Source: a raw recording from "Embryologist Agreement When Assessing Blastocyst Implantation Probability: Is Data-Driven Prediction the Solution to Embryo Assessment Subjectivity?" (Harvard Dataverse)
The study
Embryologists and a computer model graded videos of human IVF embryos for implantation probability, and three embryologists also gave morphology scores, in work on how far assessors agree. There are no treatment or control groups. The grades and outcome for this embryo are not given.

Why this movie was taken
It is one recording of many, collected as material for grading and not chosen for a particular event, so it may be uneventful. It shows one living human embryo in a round culture microwell of a time-lapse incubator (EmbryoScope-type, inferred). Grey is label-free transmitted light at a single focal plane, so out-of-focus parts are blurred; there is no fluorescent marker. The large ring is the well wall. 475 frames, about 15.1 min apart (slightly uneven), from 0.5 to 119.4 h on the instrument's clock (zero inferred to be insemination); frame 100 = 25.5 h, 200 = 50.5 h, 300 = 75.5 h, 400 = 100.6 h. Pixel size, insemination method and culture conditions are unknown; no stimulus is recorded. Made from a compressed video, shrunk, with corner labels blanked, one fixed contrast and no registration. Later frames without an embryo were cut. Abrupt whole-field changes of position, focus or brightness are probably instrument or dish handling.

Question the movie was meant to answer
How does this embryo's appearance change over the recording, when do changes occur, and what could an assessor use to grade it?

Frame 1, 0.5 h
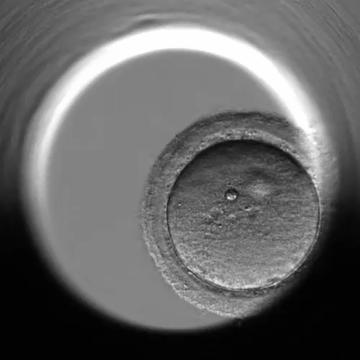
This is a single human egg at the start of development, a large cell inside the zona pellucida, the glycoprotein coat that will hold its daughter cells together. In human embryos generally, sperm-triggered calcium oscillations restart meiosis, the second polar body is extruded within hours, and two pronuclei form and then break down before first cleavage at about a day. Early divisions run on maternal RNA and protein and partition the egg without growth; the embryonic genome takes over mainly around the four- to eight-cell stage, before compaction and blastocyst formation. The recording tests whether this embryo follows that programme, and its timing, symmetry and fragmentation are what an assessor could grade.

At 0.5 h the cell is undivided, round and nearly fills its thick, rough-surfaced zona, leaving little perivitelline space. No pronuclei are visible, as expected if sperm entry was recent. The cytoplasm is finely granular, with a few coarser inclusions near the centre and one round refractile body, probably lipofuscin-like or lipid material rather than a nucleus. No polar body is clear in this plane, so meiotic state cannot be judged. The surrounding cumulus cells are gone, which suggests denudation for ICSI, but fertilisation itself is not yet shown.

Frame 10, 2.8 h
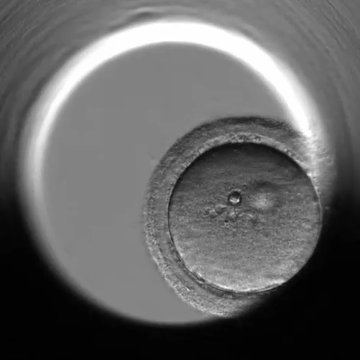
The egg is still in the stretch between sperm entry and pronuclear formation, and it shows no visible cell-cycle step. It stays single and round, with no pronuclei, and no second polar body has appeared in this plane. That does not indicate failure: after ICSI the second polar body usually emerges at around 2-4 h and pronuclei several hours later, and an extrusion above or below focus would be missed. Meiotic completion and remodelling of the sperm chromatin are probably under way but cannot be seen here.

The refractile body and the coarse inclusions beside it stay clustered in the mid-cytoplasm, with only small rearrangements, so there is no large-scale cytoplasmic flow. A smooth, blurred patch next to the refractile body, faint at 0.5 h, is clearer from 1.0 h and persists. It could be an out-of-focus polar body, a vacuole or a smooth endoplasmic reticulum aggregate, and it is too early and too indistinct to call a pronucleus.

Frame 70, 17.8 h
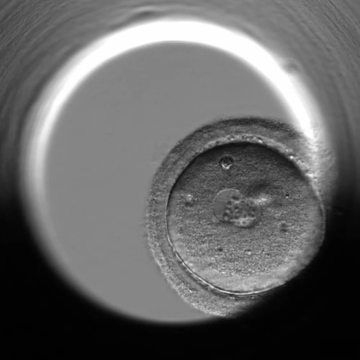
The egg completes meiosis and becomes a zygote: a second polar body probably emerges, then pronuclei assemble, grow and meet near the centre, which supports fertilisation. A second smooth, blurred patch appears abruptly at 3.3-3.5 h, where nothing lay before, while the earlier patch keeps its place. After ICSI the second polar body emerges at 3.0 ± 1.2 h on average (PMC10794723), so the old and new patches are probably the first and second polar bodies, lying out of focus over the egg, although neither is sharp enough to confirm.

Nuclear outlines are vague at 7.8 h. By 10.3-10.8 h two overlapping outlines can be made out, and by 17.8 h they are large, though overlap keeps the count provisional. Nuclear import and chromatin decondensation probably drive the swelling, with DNA replication likely under way. Dark nucleolar precursor bodies lie mostly where the pronuclei overlap, leaving the far side of one smooth. In other human zygotes, such clustering near the interface accompanies chromatin polarisation before breakdown, and assessors score it.

Meanwhile the refractile body moves steadily toward the cortex until about 12.8 h, then slows, while the other inclusions scatter from the centre. The growing sperm aster, which normally brings pronuclei together, may contribute. Neither pronuclear breakdown nor cleavage has occurred.

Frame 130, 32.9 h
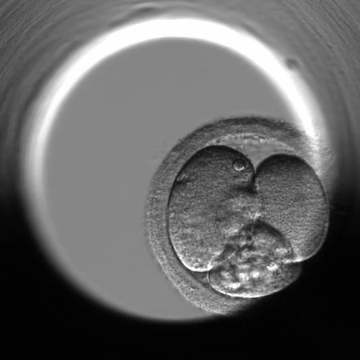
The zygote goes through its first mitosis and divides in two, but one daughter then fails to settle and is partitioned again within about 5 h. Pronuclear outlines persist at 19.8 h, one lingers at 20.1 h and none is left by 20.3 h, fitting envelope breakdown and spindle assembly. Two blurred patches remain over the egg afterwards, and one becomes two by about 21.6 h, as out-of-focus polar bodies could do if one fragments.

By 22.8 h the cortex has flattened and pulled away from the zona, probably as actomyosin tension rises. A furrow cuts in at 23.1 h and two cells are distinct by 23.6 h. From 25.3 h the daughter without the refractile body gains an inner contour, and until about 27.8 h it is broken into lobes and clear blebs. By 28.4 h these have resolved into one smooth large cell and a separate rounded body, so some lobes were probably reabsorbed.

Clustered nucleolar precursor-like spots, suggesting a reformed interphase nucleus, are visible in the smooth cell from 28.4 h and in both large cells by 30 h. By 32.9 h they are gone, through either a new mitotic entry or a focus shift. The rounded body turns coarsely vesicular and shows no nucleus. It could be a large fragment or a third blastomere; reaching three cells within 5 h is a known irregular pattern (PMC11180787). An assessor would note early, irregular division and possible fragmentation.

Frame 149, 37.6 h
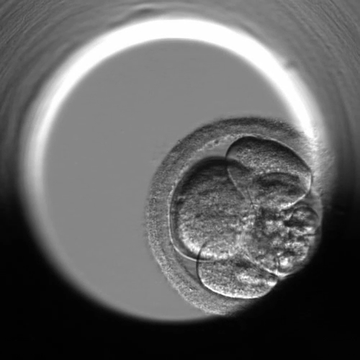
The embryo has gone through a second, again irregular, round of cleavage, so the loss of nuclear spots by 32.9 h was probably mitotic entry rather than only a focus shift. Both large blastomeres are still smooth at 33.6 h. By 34.4 h one has rounded away from the zona and the other has become lobed at one end. By 35.1 h the latter has been partitioned into a smooth cell and a lumpy mass, which by 36.1 h has broken into blebs and small fragments. Excess cortical contractility or a misplaced spindle could cause this, but neither can be seen. The rounded cell later shows a double contour, so it may have a sister above or below focus.

The earlier vesicular body keeps its outline but becomes more evenly granular, favouring a blastomere with overlying fragments, although no nucleus is evident.

After 36.1 h the arrangement changes little. An assessor would see at least three sizeable, unequal cells and substantial fragmentation; overlap prevents a firm count.

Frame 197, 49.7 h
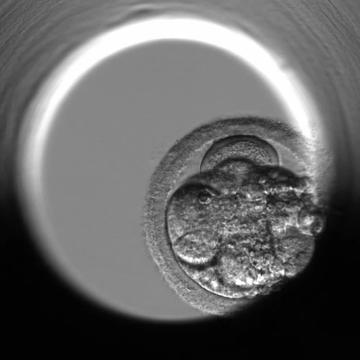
The embryo passes through a long interphase and then enters a third, again irregular, round of cleavage. From 37.6 to 45.7 h the blastomeres keep their arrangement, probably replicating DNA while embryonic transcription begins to build. The double contour slowly separates into two offset outlines, strengthening the case that the rounded cell has a sister at another depth. The fragments remain beside the cells, with only local reshuffling.

Between 45.7 and 47.7 h these broad outlines give way to several smaller cells separated by a new cleft, so at least one large blastomere has divided. The cell at the opposite edge still looks unchanged at 47.7 h. By 49.7 h a smaller, rounded cap occupies its region, which could be a daughter or the same cell rounding and shifting. Coarse blebs and lobes now cross the middle, hiding cell borders; continuing cytokinesis and fragmentation explain this better than compaction, which would be early. An assessor would find division timing near normal for day 2, but uneven cells, heavy fragmentation and no reliable count.

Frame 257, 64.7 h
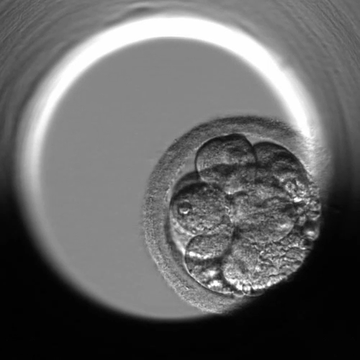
The embryo finishes its disturbed third round of cleavage and settles into another long interphase. By 52.2 h the coarse lobes across the middle have largely given way to smoother cell surfaces, so much of that blebbing was probably transient cortical activity during cytokinesis, and the earlier note overstated the permanent fragmentation. A persistent cluster of fragments remains along one flank, with another pocket beside the small cell.

From 52.2 to 62.2 h the blastomeres largely keep their places while their borders sharpen, probably during DNA replication and rising embryonic transcription. By 64.7 h the cell carrying the refractile body has rounded and separated more clearly from its small neighbour and the zona. This could be mitotic rounding, but no new division is clear. The large cell opposite keeps a ridged surface, from cortical folding or overlying fragments.

Cells stay rounded with distinct clefts, so compaction has not begun. An assessor might estimate six to eight unequal cells, though overlap limits the count.

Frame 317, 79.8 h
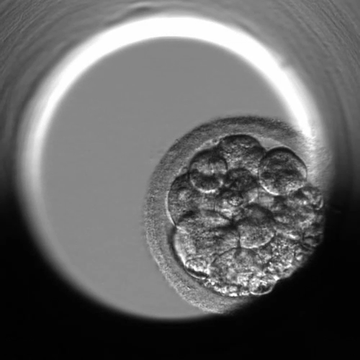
The embryo enters a fourth, staggered round of cleavage, raising its cell number without growth. The cell rounded at 64.7 h was probably in mitosis: by 67.2 h smaller outlines replace it, and the refractile body lies near the embryo's centre, apparently inherited by an inner daughter. This cytoplasmic marker then stays central. The cell at the opposite side of the embryo from the large lower blastomeres rounds fully by 69.7 h and is replaced by at least two smaller cells by 72.2 h, a clearer rounding-then-division sequence.

From 72.2 to 77.3 h rearrangement slows, probably in interphase, although small blebs appear beside one large cell. By 79.8 h two outer cells have rounded up sharply, one from a flatter shape, suggesting new mitotic entry or weaker contact with neighbours; no division is visible yet.

Distinct clefts show that compaction, which depends on E-cadherin adhesion and cortical tension, is not established. An assessor might estimate ten or more unequal cells, with persistent fragments along one flank.

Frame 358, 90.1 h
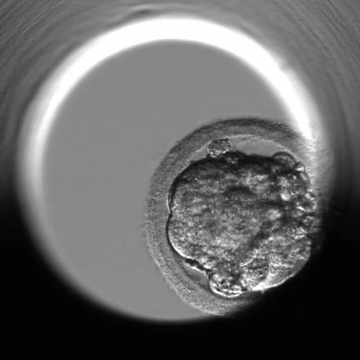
The embryo compacts into a morula, probably after one more staggered set of divisions. The cell that had rounded beside the fragmented flank spreads against its neighbours by 81.5 h, but no furrow is seen, so mitotic exit and renewed adhesion both remain possible. A temporary gap opens beneath the zona from about 82.0 h, and the blastomeres bulge separately and shift rapidly until about 85 h, the busiest stretch of the interval. Between 86.5 and 90.1 h the clefts fade and the bulges merge into a broad, smoother contour that draws back from part of the zona.

In human embryos generally, rising cortical actomyosin tension, together with E-cadherin adhesion, pulls cells together this way, preparing for inner and outer lineages. The cells have not fused; their borders have become hard to see.

Compaction is incomplete. A small lobe at the margin, distinct by about 86.3 h, is left behind as its neighbours tighten and lies outside the mass as a granular body by about 89 h, so it is probably a small cell or large fragment that failed to join. Fragments and an oblique cleft persist along the flank. An assessor would note roughly typical day-4 timing but excluded material. No blastocoel is visible.

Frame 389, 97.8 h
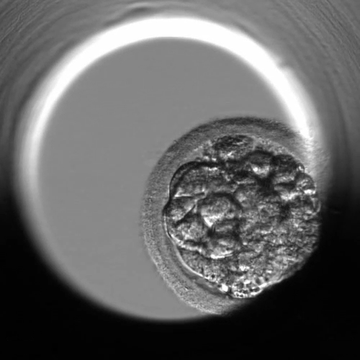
The compacted morula loosens again, probably because a wave of cell division passes through it. Until 93.8 h the mass stays largely smooth. The only break is a notch and cleft between two large bulges at 92.3-92.6 h, which have flattened again by 93.8 h. At 94.3 h one cell bulges out at the margin, and by 95.3 h many smaller cell outlines appear across the mass. A clear bleb fills part of the gap under the zona at 96.1 h and is gone by the next frame. The outlines keep rearranging until 97.8 h, when rounded cells stand out beside dark clefts. Dividing cells usually round up and weaken their contacts, so mitosis fits, though no single furrow can be followed. Partial failure of adhesion is an alternative, and the 90.1 h compaction now looks less stable than that note implied.

By 97.8 h the embryo also fills more of the space beneath the zona, and the fragments along its lower edge look flattened. Early fluid accumulation between cells could contribute, but no blastocoel is clear; the smooth round profile inside could be a cell or a small cavity. The excluded granular material becomes larger between 92.1 and 92.3 h, too abruptly for growth: more of it turning into the focal plane, or a dying cell swelling, would fit. It remains outside the mass, which an assessor would count against complete compaction.

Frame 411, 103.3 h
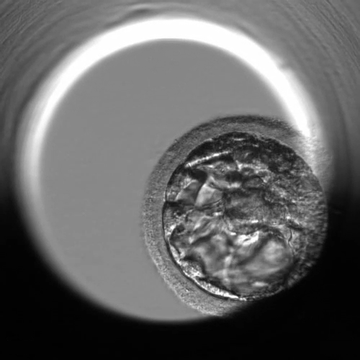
The embryo begins to cavitate, turning from morula into early blastocyst. Small clear spaces appear beside the rounded inner cell from 99.1 h, and at 99.6-100.6 h a smooth, clear area opens between it and the outer cells. By 101.6-102.3 h this is a sharply bounded cavity, walled on the zona side by thinning, stretched cells. In mammalian embryos generally, outer cells becoming trophectoderm pump sodium with Na+/K+-ATPase, water follows, and tight junctions hold the fluid in, so enough outer cells have probably polarised and sealed.

The rounded profile left uncertain at 97.8 h is granular and bulges into this space, so it is a cell, not a cavity.

Between 102.6 and 103.3 h the layout changes abruptly: the first space narrows to slivers, and a larger clear area appears on the embryo's lower side. The embryo stays pressed around nearly the whole zona and does not draw back from it, so collapse with loss of fluid is unlikely. Fluid passing between still separate pockets, or the embryo rolling inside its coat, would fit better. The excluded material looks flattened against the zona. An assessor would note blastulation starting at about 99-100 h, with no inner cell mass clearly identifiable yet.

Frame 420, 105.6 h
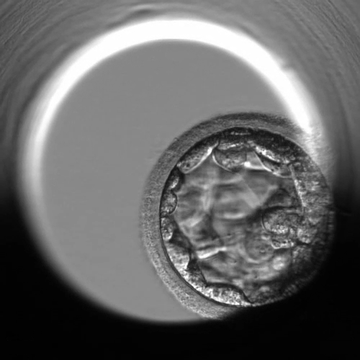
The embryo is inflating its blastocoel and has become a clear blastocyst. Between 103.3 and 103.8 h the layout switches again: the lower clear area is replaced by one large cavity on the opposite side, with a granular cell band across the lower part. Two abrupt switches within about 1.5 h, with no withdrawal of the embryo from the zona, favour rolling inside the coat or fluid shifting between pockets that then join; a collapse that lost fluid should have opened a gap. One focal plane cannot separate the two.

From 103.8 h growth is gradual. The cavity spreads into the lower band, which thins and has largely opened by 105.4-105.6 h. Outer cells still bulge inward as plump scallops, so the trophectoderm is not yet stretched flat, while blurred lines across the cavity are probably borders of cells above or below focus. The embryo widens slightly, fitting rising fluid pressure from ion-driven water entry.

A granular cluster now projects into the cavity from the fragmented flank. It is a candidate inner cell mass, but retained fragments or unsorted cells are possible, and an assessor could grade it only provisionally.

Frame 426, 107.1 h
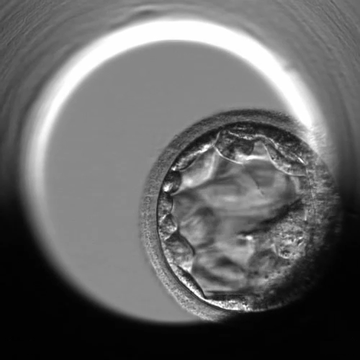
The blastocyst keeps expanding, and fluid pressure is beginning to stretch its wall. The embryo widens steadily, and the zona around it looks slightly thinner, so the embryo is probably starting to push the coat outward. The outer cells along the lower wall flatten from plump mounds into a thin layer by 106.9-107.1 h, while those on the side away from the fragmented flank remain scalloped. Stretching is therefore uneven, perhaps because neighbouring cells differ in size, tension or junction strength. One small dark cell in that wall rounds up; mitosis or degeneration could explain it.

The granular cluster loses its sharp, protruding outline between 105.6 and 106.4 h and becomes a broader mass lying along the flank. Spreading on the wall, slow rotation or a shift out of focus would all fit. Its persistence through expansion modestly favours an inner cell mass, although its coarse texture leaves fragments possible. An assessor could now score expansion more confidently than inner cell mass quality.

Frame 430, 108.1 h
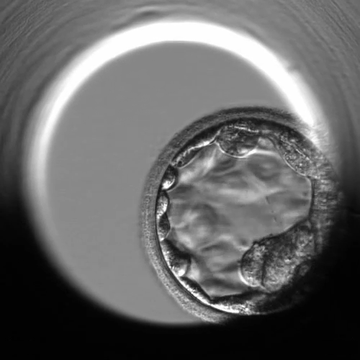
The blastocyst keeps expanding while its granular cluster resolves into a compact, cohesive mass, now a stronger inner cell mass candidate. At 107.1-107.4 h the cluster is still diffuse. By 107.6 h it has a definite border, and by 107.9-108.1 h it has a smooth, rounded tip projecting into the blastocoel and a cleft that probably marks a cell boundary. Inner cells tightening their adhesion could produce this, but local movement into the focal plane could too. A whole-field focus shift or large rotation is less likely, because the cells on the opposite wall stay sharp and in place. The smooth tip and cleft favour living cells over loose fragments, though lineage cannot be confirmed without markers.

The embryo widens slightly, consistent with continued fluid entry. Wall cells opposite the mass become shallower, while those on the upper wall stay plump, so stretching remains uneven. The small dark cell persists without visible division or breakup, leaving its state unresolved. An assessor could now begin grading the inner cell mass.

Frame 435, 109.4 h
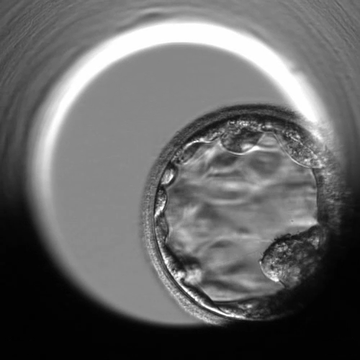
The blastocyst keeps filling while its inner cell mass candidate draws in toward the flank and becomes more compact. The cavity widens and the wall bulge seen below the mass at 108.4-108.6 h flattens by 109.1 h, fitting continued fluid pressure. The upper wall cells remain plump.

From 108.4 h the projecting tip recedes gradually, farther than wall expansion alone would carry it, and the cleft becomes less distinct. Cell adhesion and cortical tension probably pull the mass together, although slow turning through the focal plane could foreshorten it. Its cohesion still favours living inner cells over loose fragments.

Fine strands also appear in the cavity: short ones above the mass until 108.6 h, then a longer, faint line reaching toward its tip by 109.1-109.4 h. These resemble the cytoplasmic strings that link inner cell mass and trophectoderm in other human blastocysts, but their far ends and function are unresolved. A wall cell opposite the mass develops a rounded bleb or vesicle, so its health is uncertain.

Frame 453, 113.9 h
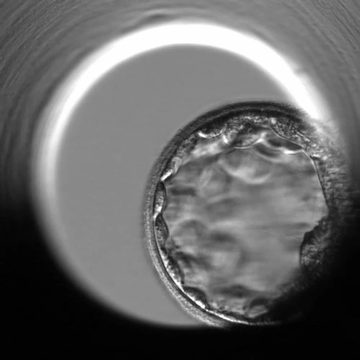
The blastocyst contracts briefly and then resumes expansion, while its inner cell mass candidate shrinks in this plane. Between 110.4 and 111.4 h the whole embryo recoils: the wall above the mass moves inward and thickens, and the surrounding zona shrinks by about 3% in diameter, most of it within a single frame step. The outer cells look more scalloped through 112.4 h. The lost size is regained by about 113.2 h, and by 113.9 h the upper cells are shallower and the embryo is wider than before. Because the coat itself tightens, this is a real loss of volume, probably a wall contraction or brief fluid leak followed by renewed pumping. It is far smaller than the halving of volume used to define collapse in one clinical series (PMC6993169).

From 109.9 to about 110.9 h a small dark bead seems to travel along the fine strand toward the mass. Vesicle-like bodies move both ways along cytoplasmic strings in other human blastocysts (PMC10366360), so transport is plausible. The strand shortens to a stub by 111.6 h and is then lost.

The mass rounds up smoothly by 110.9-111.6 h, then recedes to a low mound by 113.9 h. Tighter packing could explain the rounding, but so large a loss of profile more likely includes rotation out of focus, or flattening against the wall; cell loss is not shown. The bleb opposite also fades. An assessor would favour the earlier views for inner cell mass grading.

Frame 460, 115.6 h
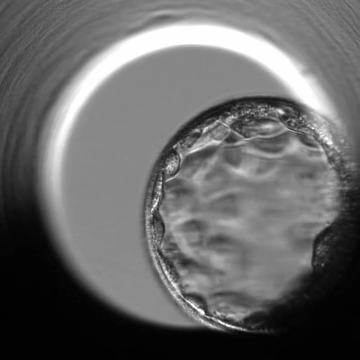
The blastocyst is now expanding quickly, and rising blastocoel pressure is stretching the trophectoderm and its coat. The embryo widens by roughly 5% in both directions between 113.9 and 115.6 h, and the zona thins, most clearly beside the cells opposite the mass. Continued ion pumping through a well-sealed epithelium would explain this, and it supports reading the earlier slackening as a brief setback. The upper wall cells, plump until now, lengthen into shallow, overlapping profiles from 114.9 h, with sharp borders crossing between them, so stretching now reaches the region that had lagged.

One trophectoderm cell on the upper wall, away from the mass, bulges into the cavity as a granular sphere by 115.4-115.6 h. Mitotic rounding is plausible, but no division is visible, and the cell could instead be detaching or entering focus.

The inner cell mass candidate stays a low mound, smoother from 114.9 h, and moves outward with its wall. An assessor could grade expansion higher, while the size of the mass remains uncertain.

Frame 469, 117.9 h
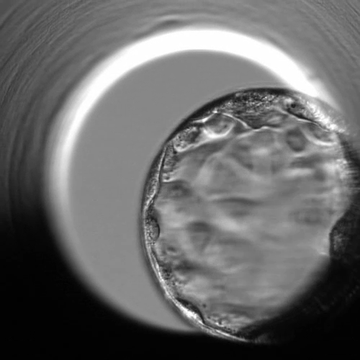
The blastocyst keeps inflating fast, its visible height growing by a further 8% or so between 115.6 and 117.9 h, or roughly a quarter more volume if it expands evenly. Sustained ion pumping and tight junctions probably keep water accumulating. The zona beside the cells opposite the mass thins further, but no breach or hatching is visible.

The granular trophectoderm sphere still bulges at 116.4 h, then sinks back from 116.9 h and lies along the wall by 117.9 h. It was therefore not being shed; mitotic rounding and re-spreading would fit, but no furrow or identifiable daughters are seen. Along the upper wall, a lens-shaped cell loses its distinct outline by 116.4 h, leaving a granular sheet, while one neighbour stays plump. Cells are probably spreading and shifting through focus as the wall stretches, still unevenly.

The inner cell mass candidate moves outward with its wall and remains a low mound. It now lies in the shadow of the well wall, so its darkness is no sign of degeneration and its base is hidden. An assessor could call this an expanded, unhatched blastocyst, with inner cell mass grade still provisional.

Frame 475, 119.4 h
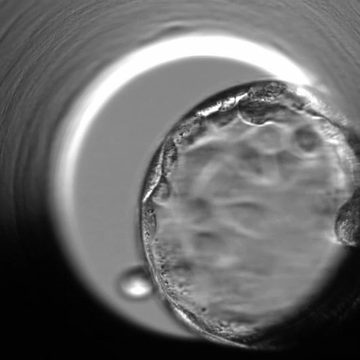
The blastocyst is still inflating at the end of the recording, its height growing about another 5%, so its trophectoderm is probably still pumping ions and holding fluid. Stretching now reaches the plump cell left on the upper wall: from 118.4 h it loses its lens shape, and by 119.1 h a thin strip occupies its place. Its granular neighbour instead keeps a thick profile and gains a rounded, sharply bordered edge, perhaps through local cortical tension. A small wall cell opposite the inner cell mass candidate also bulges inward from about 118.5 h.

That candidate moves outward with the wall, and the part still in view becomes a more rounded, undercut knob by 119.4 h. This favours a cohesive mass over simple flattening, though turning into view could contribute. Its base now runs off the edge of the recorded field, so its full size cannot be judged.

A smooth refractile sphere appears outside the thinned zona only at 119.4 h. A drifting droplet or an extruded bleb is possible, but no breach connects it to the embryo, so hatching is unproven. An assessor would grade an expanded day-5 blastocyst, weighed against irregular cleavage, fragmentation and an uncertain inner cell mass.

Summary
A human embryo first divides the egg's cytoplasm without growing, then uses adhesion and ion-driven fluid transport to build a hollow blastocyst. This egg probably extruded its second polar body at about 3.5 h, formed apparent pronuclei by 10.3-17.8 h, lost them by 20.3 h and cleaved in two at 23.1-23.6 h. One daughter then lobed and was partitioned again by 28.4 h. The next rounds of cleavage (about 34-36 and 46-52 h) also produced unequal cells, blebs and fragments. A staggered fourth round ran from about 65 h.

The blastomeres compacted incompletely at 86.5-90.1 h, leaving material outside, then loosened at 94.3-97.8 h, probably through mitosis. Cavitation began at 99.1-102.3 h. Na+/K+-ATPase and tight junctions, known drivers in other mammalian embryos, probably filled the blastocoel. After abrupt layout changes at 102.6-103.8 h, without withdrawal from the zona, the cavity enlarged, apart from a small contraction at 110.4-111.4 h that was regained by about 113 h. By 119.4 h the embryo was about 1.7 times the egg's diameter, inside a much thinner zona. The trophectoderm stretched unevenly, and a cohesive inner cell mass candidate persisted on one flank.

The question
The movie answers the question partly. It clearly shows the order and approximate timing of change: single cell (0.5 h), irregular cleavage (23-52 h), partial compaction (90.1 h), loosening (97.8 h), cavitation (about 99-100 h) and expansion (103.8-119.4 h). An assessor could credit blastulation timing and strong expansion, and mark down uneven cells, early repartition of one daughter (25.3-28.4 h), fragmentation (36.1 and 49.7 h) and excluded material (90.1-97.8 h). Inner cell mass is best graded at 107.9-111.6 h, because its profile later changes and it passes into shadow and off the field. Pronuclear number, cell counts, inner cell mass size and trophectoderm cell number stay uncertain in one focal plane. Hatching is unproven, and implantation potential cannot be judged without an outcome.

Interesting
1. A small lobe at the embryo's margin at about 86 h was left out of compaction and became a separate granular body by 89 h; the excluded material then looked larger abruptly at 92.3 h. It could be a small cell shut out because it was abnormal, or a fragment. Partial compaction goes with lower blastocyst formation in one clinical series (PMC9883889). Exclusion is fairly certain; cell identity and abnormality are not. Multi-plane tracking and separate chromosome sequencing of excluded and retained cells would test this.

2. Compaction loosened shortly before cavitation. Mitotic rounding could temporarily weaken contacts, or adhesion could be unstable. Loosening is fairly certain, its cause is not. Live imaging of chromatin, E-cadherin and myosin in donated embryos would separate these.

3. Neighbouring trophectoderm cells flattened at different times: at 109.4 h some were thin and others plump, and one thick cell remained at 119.4 h. They may differ in tension, division state or maturity. Uneven stretching is fairly certain, though focus affects single cells. Three-dimensional imaging with junction, myosin and CDX2/GATA3 staining, plus laser ablation to compare tension, would test it.

